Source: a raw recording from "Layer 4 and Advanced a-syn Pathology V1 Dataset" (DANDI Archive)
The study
Alpha-synuclein preformed fibrils, which seed Lewy-like aggregates, were injected into mouse primary visual cortex (V1), and neuronal calcium was imaged there in vivo months later.

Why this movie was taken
It is one of many runs collected to follow layer 4 activity 3-6 months after injection. This is a live Scnn1a-Cre:GCaMP8s mouse at 4 months; the file does not say whether it got fibrils or was a control. The run is labelled DG, read as drifting gratings; stimulus times are not stored. GCaMP8s, targeted mainly to layer 4 excitatory neurons, brightens when they fire and does not label aggregates. Left: two-photon fluorescence, fixed contrast. Right: same field, dF/F against each pixel's 30th percentile in this clip, black 0% to white +100%; fine speckle is noise and embossed edges are tissue motion. The clip is an excerpt (raw frames 125-724 of 1500, at 10 Hz), 4 frames averaged into each, so 0.4 s per frame, 0 to 59.6 s. Frames were rigidly aligned and smoothed; bleaching was not corrected. Spatial scale is not recorded; the picture may be rotated or mirrored. Nobody chose it for its content; it may be uneventful.

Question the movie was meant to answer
Which labelled cells, if any, change in fluorescence during this visual stimulation run, when, and how are any changes distributed across the field and over time?

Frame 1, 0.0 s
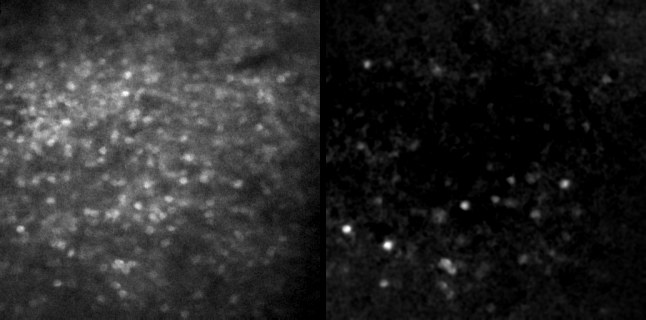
These are layer 4 excitatory neurons in the visual cortex of a live mouse, packed as small round somata within a haze of labelled dendrites and axons. In V1 generally, they receive thalamic input driven by the retina, excite one another, and pass activity to layer 2/3, while local inhibition keeps their firing sparse. Spikes open voltage-gated calcium channels, and GCaMP8s brightens as it binds the incoming calcium, so each flash is a smoothed report of recent firing. Drifting gratings should recruit cells according to orientation, direction and receptive field position. The months-long question is whether seeded alpha-synuclein alters this, but this animal's treatment is unknown and aggregates are not labelled.

At the start, the network is sparsely active. Hundreds of somata are visible, yet only a handful stand well above their own baseline, two of them near or beyond a doubling, with several weaker ones scattered between. These active cells lie mostly outside the densest, brightest patch of somata, whose resting brightness probably reflects expression, focus or optical access more than firing. Their calcium may have risen before the clip began, and without stimulus times I cannot tell grating responses from spontaneous firing.

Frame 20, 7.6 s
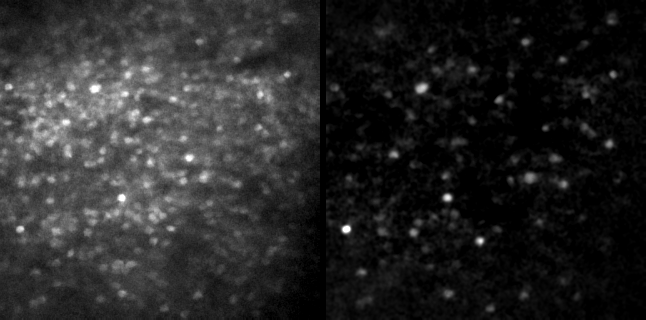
Activity passes from one sparse set of layer 4 neurons to another, without the whole population firing together. Of the two strongest starting cells, one stays high for about 3 s and then fades, reaching about a third of its level by 4.4 s. GCaMP8s generally decays faster than that after brief firing, so this cell probably kept spiking before its rate fell. The other dims within about 2.5 s, then jumps from about 20% to a doubling within 0.4 s at 6.8 s and holds to 7.6 s, so it fired a second, sustained burst. A third cell peaks near 1.2 s and declines slowly.

Around 4 s almost no cell stands far above baseline. At 5.6 s one mid-field neuron jumps from near baseline to nearly a doubling and stays there, another starts at 6.8 s, and a neuron inside the dense patch climbs from 5.6 to 7.2 s, so that patch is not silent. The faint haze also lifts near 4.8 s and again around 7 s, perhaps from neurite activity, though slight tissue motion could do the same.

The lull and recruitment could reflect a change of grating, but spontaneous firing or a shift in arousal would look similar. Active cells remain scattered among quiet neighbours, as expected for mixed tuning in mouse V1.

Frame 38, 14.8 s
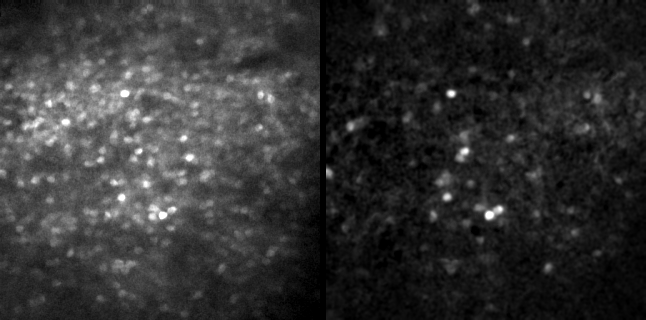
The active set turns over again, with one neuron holding on while others drop out. The mid-field cell already lit at 7.6 s brightens further by 8.8 s, stays near a doubling past 12 s, and is still about three quarters of a doubling above baseline at 14.8 s. GCaMP8s would not hold a brief burst that long, so this cell probably kept spiking for several seconds. The cell that flashed at 7.6 s stays saturated to about 9 s, dims by 11 s, rises again abruptly at 11.6 s and is near baseline by about 13.6 s, so its firing comes in repeated bursts.

After a lull around 11 to 12 s, a neuron bordering the dense patch jumps from near baseline to most of a doubling at 13.2 s. Two adjacent cells, weakly active since about 11 s, strengthen with it. In another neighbouring pair, one cell has been moderately active since about 9 s and climbs to a doubling by 14.8 s, while its partner flares from near baseline only then. Shared thalamic or local input could explain such pairs, though out-of-focus signal can mimic it. A new grating is one possible trigger, as is spontaneous firing. The haze lifting at 14.8 s may be neurites or slight tissue motion.

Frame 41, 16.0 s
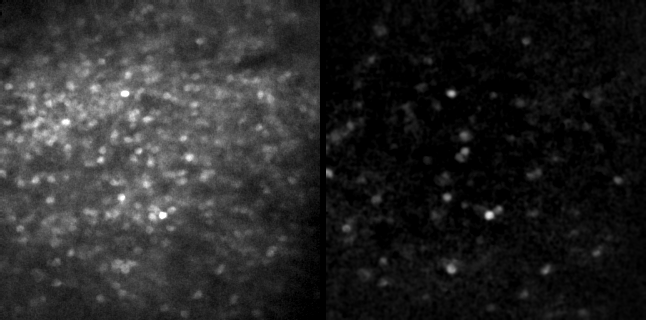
The burst of recruitment around 14.8 s is winding down, with most active layer 4 neurons firing less at about the same time. The neuron bordering the dense patch holds to 15.2 s and then loses about a third of its signal by 16.0 s, while the brighter of the two adjacent mid-field cells dims steadily by about half. In the neighbouring pair, one cell loses most of its signal within about 0.8 s, close to what indicator decay after firing stops would give, while its partner stays well above baseline and probably still fires. Their different time courses argue against one being only blurred light from the other.

The decline is not universal. A neuron in a small cluster far from the dense patch climbs from faint to clearly active by 16.0 s, while another briefly rises at 15.2 s and fades. The diffuse haze sinks along with the somata, which fits falling neurite activity, though streaking at 15.2 s shows tissue motion contributes. A grating ending or an arousal shift could produce this shared decline.

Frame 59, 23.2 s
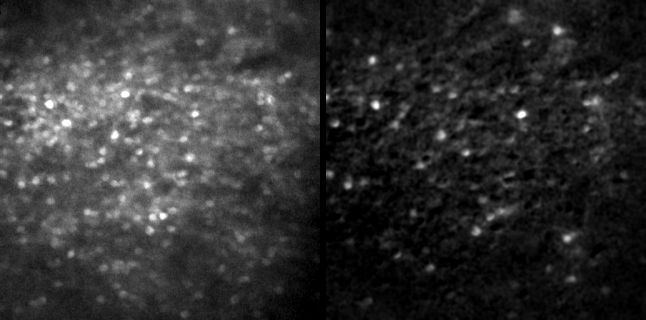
The layer 4 network rebounds from the 16 s dip within about 1.2 s, and different neurons then take over one after another. At 17.2 s several neurons in and beyond the dense patch light up together, and one of the two adjacent mid-field cells surges to most of a doubling while its partner stays much weaker. They may share input, but their outputs clearly differ. The neuron bordering the dense patch also recovers, so its earlier decline was a pause.

Most of this set fades by 19.6 s as other cells rise. One climbs from near baseline to most of a doubling by 19.6 s, stays bright through 20.8 s and is nearly gone by 23.2 s. Another peaks near 19 s but settles to a lower level lasting through 23.2 s, which suggests continued firing. A third stays high from 20.8 s, and a dense-patch neuron jumps from near baseline at 22.4 s and is brightest at 23.2 s. Successive gratings engaging differently tuned cells could produce this relay, as could spontaneous activity. Tissue motion makes the faint streaks at 23.2 s unreliable as neurite signals.

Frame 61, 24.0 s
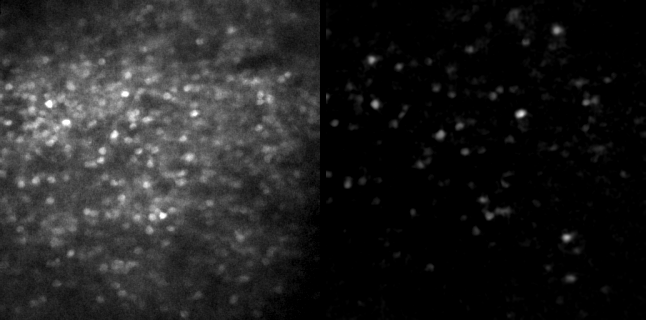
The layer 4 network slides into another lull, with most active neurons firing less and no strong new set taking over. Many somata dim between 23.2 and 24.0 s. Two weaker cells well away from the dense patch lose most of their signal, a fall quick enough to be GCaMP8s decay after firing slows or stops. The strongest mid-field neuron dims only slightly, so it probably still fires, and several others hold intermediate levels. A few neurons rise faintly, including one beside another active mid-field cell, but none approaches a doubling.

The diffuse haze drops sharply and its streaks vanish by 24.0 s. This supports tissue motion behind much of the 23.2 s haze, although falling neurite activity may add to it. A small focus shift could also dim many cells together, so only part of the decline is securely neuronal. A grating ending or spontaneous fluctuation remains possible.

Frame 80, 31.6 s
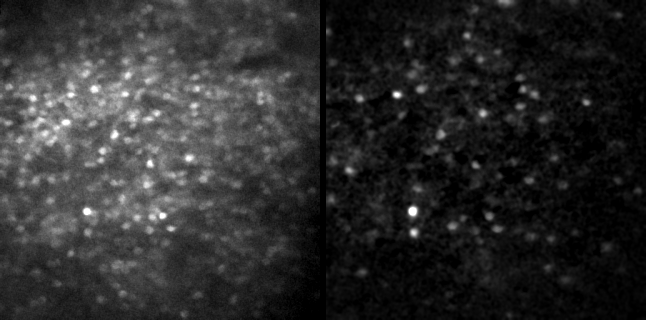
The layer 4 network comes out of its lull by recruiting a local group of neurons, then hands the strongest activity to other cells. As the strongest mid-field neuron from 24 s fades, one cell far from the dense patch brightens by 25.2 s, dims by 28.0 s and recovers by 29.2 s, which suggests renewed firing. Four neighbouring somata switch on one after another between 25.2 and 26.0 s, each within about 0.4 s, two of them approaching a doubling. They sag to a third or less of their peak by 28 to 29.6 s, then rise together again, more weakly, near 30.0 to 30.4 s and weaken by 31.6 s. Two shared rises point to two bouts of firing; common thalamic or recurrent input could explain the grouping, as could chance.

A nearby neuron reaches about a doubling by 27.6 s, falls to about two thirds of that at 30.4 s and surges again by 31.2 s, joined by an adjacent cell. Two dense-patch neurons flare from 29.6 s; one stays near a doubling to 31.6 s while the other declines to about half. The haze falls at 29.2 s while several somata hold their signal, so focus or neuropil changes alone cannot explain them. Successive gratings or spontaneous firing both remain possible.

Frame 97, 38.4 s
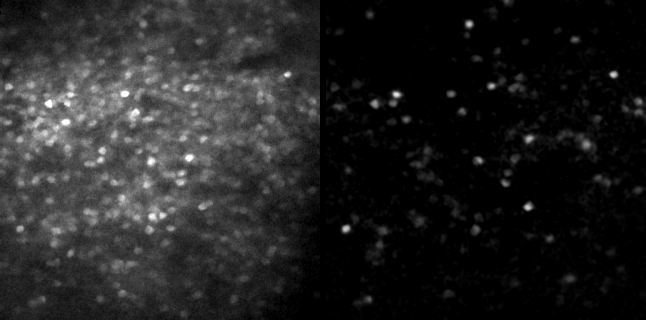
The layer 4 network passes through another lull near 36 s, then recruits a widely scattered new set from about 37.2 s. The neuron that surged at 31.6 s stays bright to about 33 s, then fades over several seconds, slower than GCaMP8s decay alone, so its firing probably tapered off. Its adjacent partner is nearly dark by 32.8 s, so their shared activity was brief.

The neuron bordering the dense patch, active in earlier episodes, jumps from baseline at 34.0 s, peaks around 35.6 s and weakens as a dense-patch cell, moderately active throughout, strengthens from 37.6 s with neighbours that are already levelling off or fading at 38.4 s. In a touching mid-field pair, one cell flashes near 35 s and dims while the other becomes the brighter, so each has its own output.

One neuron far from the dense patch flares at 37.2 to 37.6 s and is almost gone at 38.4 s. Another, bright at the start of the clip, surges to a doubling at 37.6 s, so it is re-recruited, and several distant cells light up by 38.0 to 38.4 s. The haze falls across most of the field meanwhile, so a general neuropil rise does not explain these somatic signals. A new grating or spontaneous firing could.

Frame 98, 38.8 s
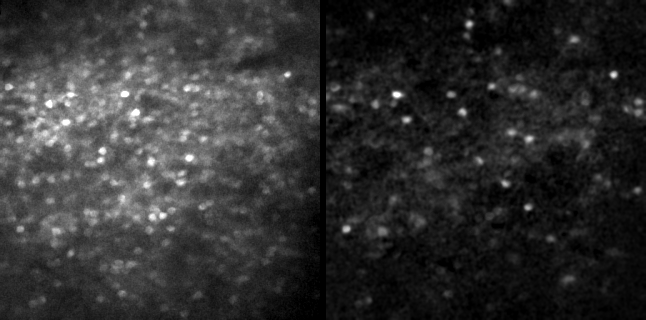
The layer 4 network keeps reshuffling within 0.4 s: some neurons in the set recruited at 38.4 s are still building calcium while others are already falling. The strongest dense-patch neuron brightens again, but the two neighbours that rose with it dim, so any shared drive was brief or unequal. A second dense-patch cell and another beside the patch strengthen, and a mid-field neuron goes from near baseline to clearly active, probably a new burst. In a close mid-field pair, one cell brightens as the other nearly disappears, and several other mid-field cells weaken.

The diffuse haze also lifts across nearly the whole field, reversing its earlier fall. Synchronous neurite activity, from a new grating or a rise in arousal, could do this. However, dark edges beside some somata point to tissue motion or a focus shift, which makes the weakest somatic changes uncertain. The opposite changes in nearby cells are harder to explain by a uniform shift, so the larger ones probably reflect firing.

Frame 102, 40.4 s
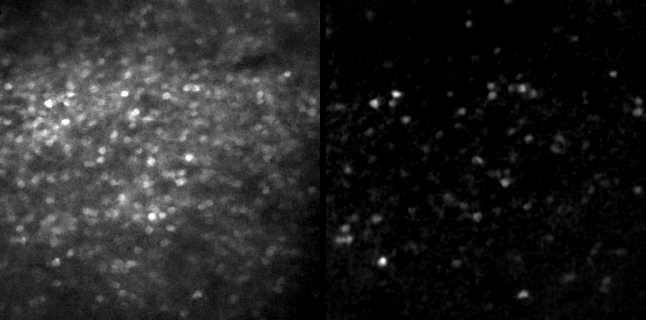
The layer 4 network is winding down from its 38 s recruitment, while a few neurons start new bursts. The scattered distant cells and several mid-field neurons dim progressively over 1.6 s, gradually enough to suggest firing tapering off together with indicator decay. The strongest dense-patch neuron stays near its peak to 40.0 s and dims only slightly afterward, so it probably keeps spiking.

Meanwhile, a mid-field neuron rises beside an already active neighbour by 39.6 s and holds, near a small group that also stays active. Far from the dense patch, one neuron rises at 40.0 s, and another jumps from near baseline to about a doubling at 40.4 s, when a dense-patch cell also strengthens. These late onsets run against the general decline, so they probably reflect firing.

The haze sinks over several frames, which fits waning neurite activity after 38.8 s, although focus drift could contribute. A grating change or spontaneous turnover remains possible.

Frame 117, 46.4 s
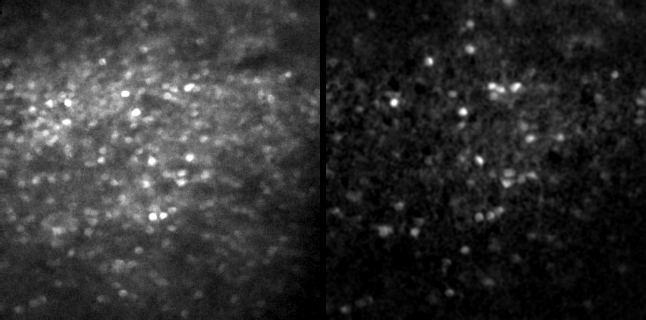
The layer 4 network recruits a scattered set by 42.4 to 43.2 s, and this time a core of it keeps firing while other cells come and go. The distant cell that doubled at 40.4 s is dark by 41.6 s, so its burst was brief. Two mid-field neurons then strengthen by 42.4 s and stay high to 46.4 s. That outlasts GCaMP8s decay after one burst, so they probably keep spiking. Several other neurons that were near baseline for the first half minute, spread across the field, also now stay raised between their peaks, which could be a sustained shift in drive or a slow change of focal plane. One isolated cell flares alongside the core but is nearly gone by about 45 s.

In the dense patch, one neuron brightens from 44.4 s as its previously strongest neighbour fades. At 46.4 s, two more cells flare just beyond the patch.

The haze lifts at 43.2 s, collapses by 44 s while the core stays bright, then rises by about 11% at 46.4 s. Neuropil activity would fit, but most quiet somata brighten by the same fraction and only a few show as dark spots, so the rise does not separate active neurites from silent cells and a focus shift could mimic it. A grating driving the core is plausible, though persistent spontaneous firing would look alike.

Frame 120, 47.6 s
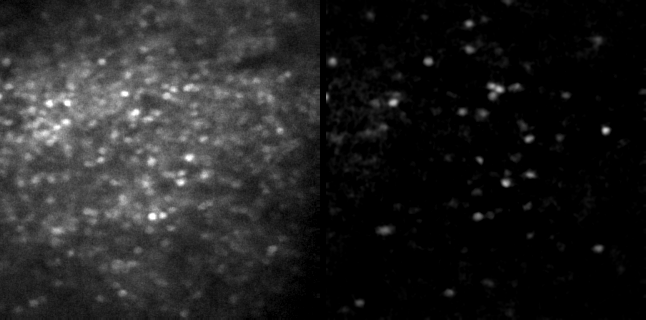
The layer 4 network is winding down from its 46.4 s peak, as many neurons fire less while a few start new bursts. The two mid-field neurons that had stayed high since 42.4 s now let go: one loses about half of its signal by 47.2 s, and the more elongated one dims from 46.8 s to under half by 47.6 s, fast enough to be mainly GCaMP8s decay after firing slows. In a tight cluster of three somata, two strengthen at 46.8 s and all three stay active as a brighter neighbour fades, so adjacent cells again have separate outputs.

Far from the dense patch, one neuron jumps from near baseline to about a doubling at 47.2 s and is still strong at 47.6 s, while another peaks at 47.2 s and weakens. These onsets run against the general decline, so they probably reflect firing.

At 47.6 s the haze collapses within 0.4 s almost everywhere except around the dense patch. Neuropil activity may have ended unevenly, but tissue tilt or a focus shift could do this and exaggerate the somatic dimming. A grating change or spontaneous turnover remains possible.

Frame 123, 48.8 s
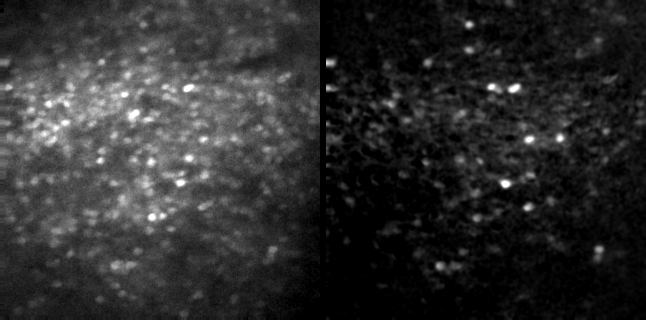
The layer 4 network swings from winding down to a new synchronous recruitment, with several mid-field neurons starting or intensifying firing within about 0.8 s. One cell begins rising at 48.0 s. By 48.4 s, the elongated signal beside the three-soma cluster, perhaps two touching somata, which had just faded, and another mid-field neuron jump from faint to most of a doubling, while two already active cells strengthen. Most hold or climb to 48.8 s, so they probably keep spiking. Within the cluster, one soma brightens as the other two fade, again showing separate outputs despite possible shared input.

The distant neuron that doubled at 47.2 s falls to less than half its peak by 48.4 s, so its burst was brief, and a dense-patch cell also fades. The tight shared onset would fit a new grating, though a spontaneous event or arousal could do the same. The haze also lifts, but curved edges around somata at 48.8 s show tissue motion, so only the large somatic rises are secure.

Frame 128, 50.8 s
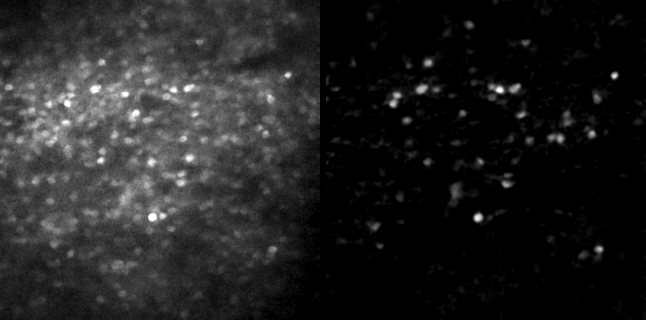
The layer 4 network hands activity from the set recruited at 48.8 s to a new scattered set while the imaged plane briefly shifts. The haze peaks at 49.2 s, most strongly away from the dense patch, and sinks to near nothing by 50.8 s. Quiet somata brighten by only about 6% at that peak while the surrounding neuropil gains about 17%, leaving dark soma-sized spots. That would fit active neurites among silent cells, but somata visibly blur at 49.2 s and sharpen by 50.0 s as most spots close, so defocus, perhaps from the animal moving, probably produced much of the pattern.

The mid-field neurons recruited earlier dim over about 2 s, suggesting firing tapers off. Two adjacent cells flare at 49.6 s; one fades quickly while the other holds to 50.8 s, so it probably keeps spiking. Several dense-patch neurons and one distant cell also rise by 50.0 s and persist. Other somata emerge beside fading ones by 50.4 s, possibly just entering focus. The turnover fits a grating change or an arousal shift.

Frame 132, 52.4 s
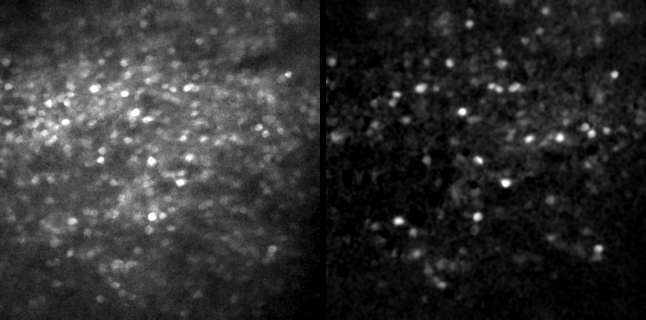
The layer 4 network recruits a new scattered set of neurons within about 1.2 s, while much of the previous set keeps firing at a lower level, so that more cells are active together at 52.0 to 52.4 s than at any earlier moment. A neuron near the dense patch, moderate at most until 51.2 s, jumps to about a doubling by 51.6 s and holds. A mid-field neuron climbs in steps to a similar level by 52.0 s. Another cell on the far side of the mid-field emerges at 51.6 s and keeps strengthening, so recruitment is staggered and these cells probably fire repeatedly. Two neighbours in a mid-field row also brighten by 52.4 s. The strongest cell at 50.8 s dims by 51.2 s but stays active.

The haze rises broadly from 51.6 s. Dark soma-sized spots are common at 51.6 to 52.0 s but mostly close by 52.4 s, when quiet somata have brightened as much as the haze and look sharper. Motion or refocusing therefore explains these gaps better than silent cells amid active neurites, and only the large somatic rises are secure. A new grating or an arousal shift could drive them.

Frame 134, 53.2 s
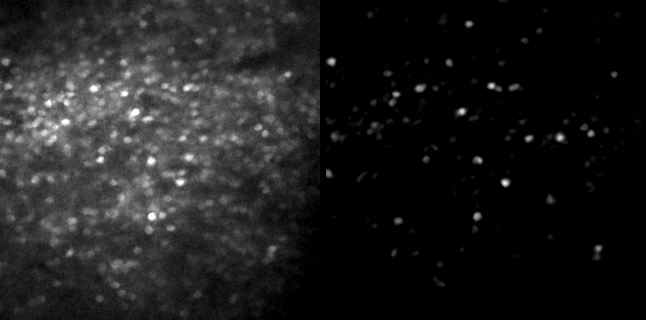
The field-wide rise of 52.4 s reverses within about 0.8 s, while a core of layer 4 neurons stays active. The haze falls from about 11% above to about 11% below its usual level, and quiet somata and the field's dim edges fall with it, yet the strongest mid-field neuron barely dims, and the neuron near the dense patch and the two in the mid-field row remain clearly active. These cells probably keep spiking, with part of their dimming coming from loss of the overlying haze.

Other cells drop out faster. An isolated neuron on the dense-patch side loses over half of its signal, and one at the far margin loses most, consistent with GCaMP8s decay after firing slows. In a touching mid-field pair, one cell holds as its partner fades. Beside the dense patch, a neuron at the field's edge rises by 52.8 s and holds against the general decline, so it probably started a new burst, although motion is hard to exclude there.

Waning arousal or a grating ending could quiet the neuropil, but a shift of the focal plane would also dim neurites and quiet somata together.

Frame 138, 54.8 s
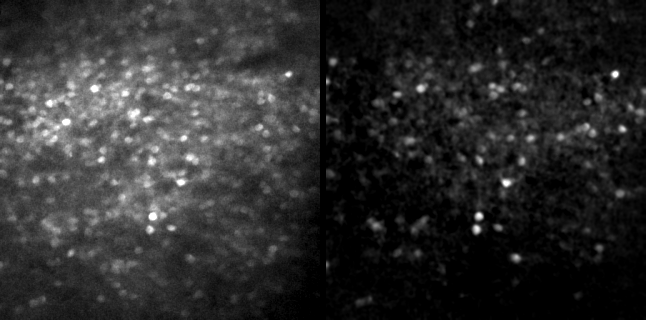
The layer 4 network starts a new recruitment within 0.4 s of the 53.2 s dip, led by one local group and one distant neuron. In a tight trio of somata, the already active cell strengthens and its two neighbours rise together by 53.6 s. The third weakens after 54.0 s, while the other two stay near or above a doubling to 54.8 s. Shared input could start the trio together, but its members clearly sustain different firing. The distant neuron also approaches a doubling by 54.0 s and holds, so it probably keeps spiking.

Some earlier activity tapers off: a neuron near the dense patch declines gradually, to under a third of its 53.2 s level by 54.8 s, and the mid-field row weakens. The strongest mid-field neuron at 53.2 s persists, and another far-side cell joins at 54.4 to 54.8 s.

The haze returns more slowly and unevenly, staying low around the trio. Neuropil activity could follow the somatic onset, though tissue tilt could shape this pattern. A new grating or spontaneous firing remains possible.

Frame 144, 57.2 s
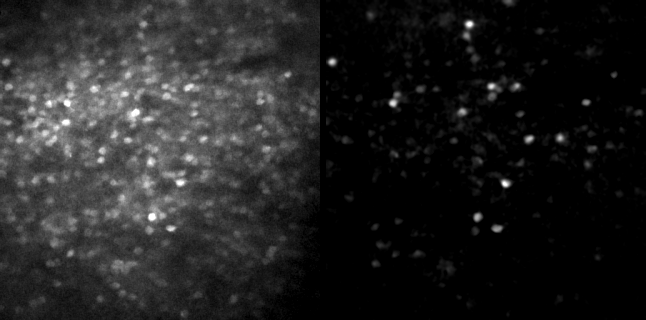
The layer 4 network gradually replaces the set recruited at 53.6 s, with new cells starting one by one instead of together. The distant neuron fades from 55.6 s and is nearly silent by 57.2 s, slowly enough to suggest tapering firing. In the trio, one sustained member loses most of its signal by 56.0 s, while the member that had dropped out flares at 57.2 s. In another three-soma cluster, two cells peak at 55.2 s, then the third becomes the strongest by 56.4 s. Both groups thus trade activity among touching cells.

A mid-field neuron flares at 55.6 s and decays over about 1.6 s. Two others rebuild from 56.0 s and hold, as do one at the field's margin and a dense-patch neuron, while a cell beyond the patch climbs to about a doubling.

The haze drops by 56.0 s, and its embossed return at 56.8 s is mostly motion. The persistent somata therefore probably reflect firing; staggered onsets fit spontaneous turnover at least as well as one new grating.

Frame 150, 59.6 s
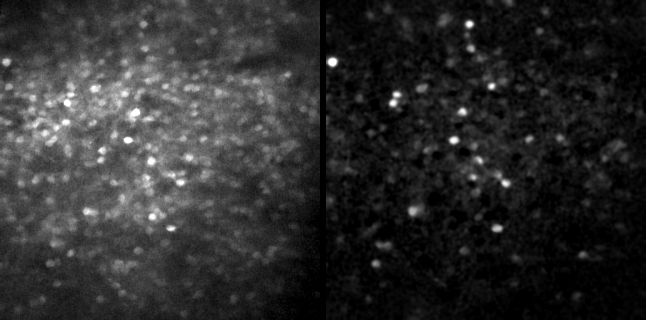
The layer 4 network ends the clip with another staggered handover, passing strong activity between nearby neurons. One mid-field cell rises at 57.6 s, peaks at 58.0 s and fades, while a close neighbour emerges at 58.4 s, reaches about a doubling by 58.8 s and stays bright, so it probably keeps spiking. In a touching dense-patch pair, the weaker cell climbs to match its partner by 58.8 s. A neuron at the field's edge surges from 58.4 s, and several mid-field cells start at 59.2 to 59.6 s. Meanwhile two far-side neurons and part of the three-soma cluster taper off.

The haze vanishes at 58.0 s, then returns by 59.2 s. A minority of somata show as dark gaps, but quiet somata on average brighten as much as the haze, so neuropil activity and refocusing cannot be told apart.

Across the minute, small, scattered sets keep replacing one another, with no whole-population response. The number of cells clearly active at once grows from about 7 in the first 10 s to about 17 in the last, almost entirely because some 13 neurons, near baseline early on, stay raised from about 38 to 42 s onward. Sustained firing under a changed brain state could do this, but some resting somata have meanwhile grown dimmer or brighter, so slow focus drift may contribute. Without stimulus times, grating-driven and spontaneous firing remain inseparable, and nothing here reveals an effect of alpha-synuclein.

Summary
Layer 4 excitatory neurons in V1 generally receive thalamic visual input, excite one another and pass activity to layer 2/3, while inhibition keeps firing sparse. GCaMP8s reports the calcium entering with their spikes. Here small, scattered sets of neurons fired while most labelled neighbours stayed near baseline. At 0.0 s only a handful were active. Lulls near 4, 11 to 12, 16, 24 and 36 s alternated with recruitment, including a rebound at 17.2 s, a local group of four somata at 25.2 to 26.0 s and scattered sets at 37.2 to 38.8, 42.4 to 43.2, 48.4 to 48.8 and 51.6 to 52.4 s. Some cells flashed for about a second, but others stayed high for several seconds, which probably required continued spiking. From about 38 to 42 s some 13 neurons, near baseline early on, stayed raised to the end. They account for nearly all of the growth in simultaneously active cells, from about 7 in the first 10 s to about 17 in the last. The haze rose and fell across the whole field too, but quiet somata usually changed with it and motion or focus shifts contributed.

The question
The movie answers this partly. It shows that individual labelled neurons change, many reaching about a doubling, at scattered sites inside and outside the dense patch, mostly in staggered or loosely shared episodes. Clear examples are the sparse set at 0.0 s, the different set at 24.0 s, the jump at 40.4 s, the broadest recruitment at 52.0 to 52.4 s and the final set at 59.6 s. No whole-population somatic response appears. Weak changes and haze are uncertain because the tissue moved. Without stimulus times, grating responses cannot be separated from spontaneous or arousal-related firing, and tuning cannot be judged; a spontaneous run from another mouse in this dataset shows similarly sparse, slowly changing activity. The movie says nothing about alpha-synuclein's effect.

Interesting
1. About 13 neurons are near baseline for the first half minute and raised from about 38 to 42 s onward, with bursts on top; 11 of the 17 cells active at 59.6 s were also active at 52.4 s. They could be a set favoured by a lasting change of brain state or stimulus. I have high confidence in the sustained rise of their signal, low in its cause, because some resting somata changed contrast over the clip, as slow focus drift would produce. Repeated stimulus-timed trials with axial motion tracking would test this.

2. Touching neurons trade activity, as in the trio at 53.6 to 57.2 s. They may share input but differ in tuning or inhibition. I have moderate confidence in the separate time courses, low in the mechanism. Higher-resolution imaging with neuropil subtraction, per-cell tuning curves and paired recordings would help.

3. The haze swings by 10 to 20% within a second or less. In layer 2/3 of mouse V1, neuropil fluctuates coherently over at least 200 micrometres [PMC5519560], so widespread neurite activity is possible. Yet at 46.4, 52.4 and 59.6 s quiet somata brighten as much as the haze, and dark soma-sized gaps are common only when the image blurs or shifts, most clearly at 49.2 s. Confidence in a neuropil origin is low. Simultaneous pupil and running records, with a calcium-insensitive fluorophore, would separate these.

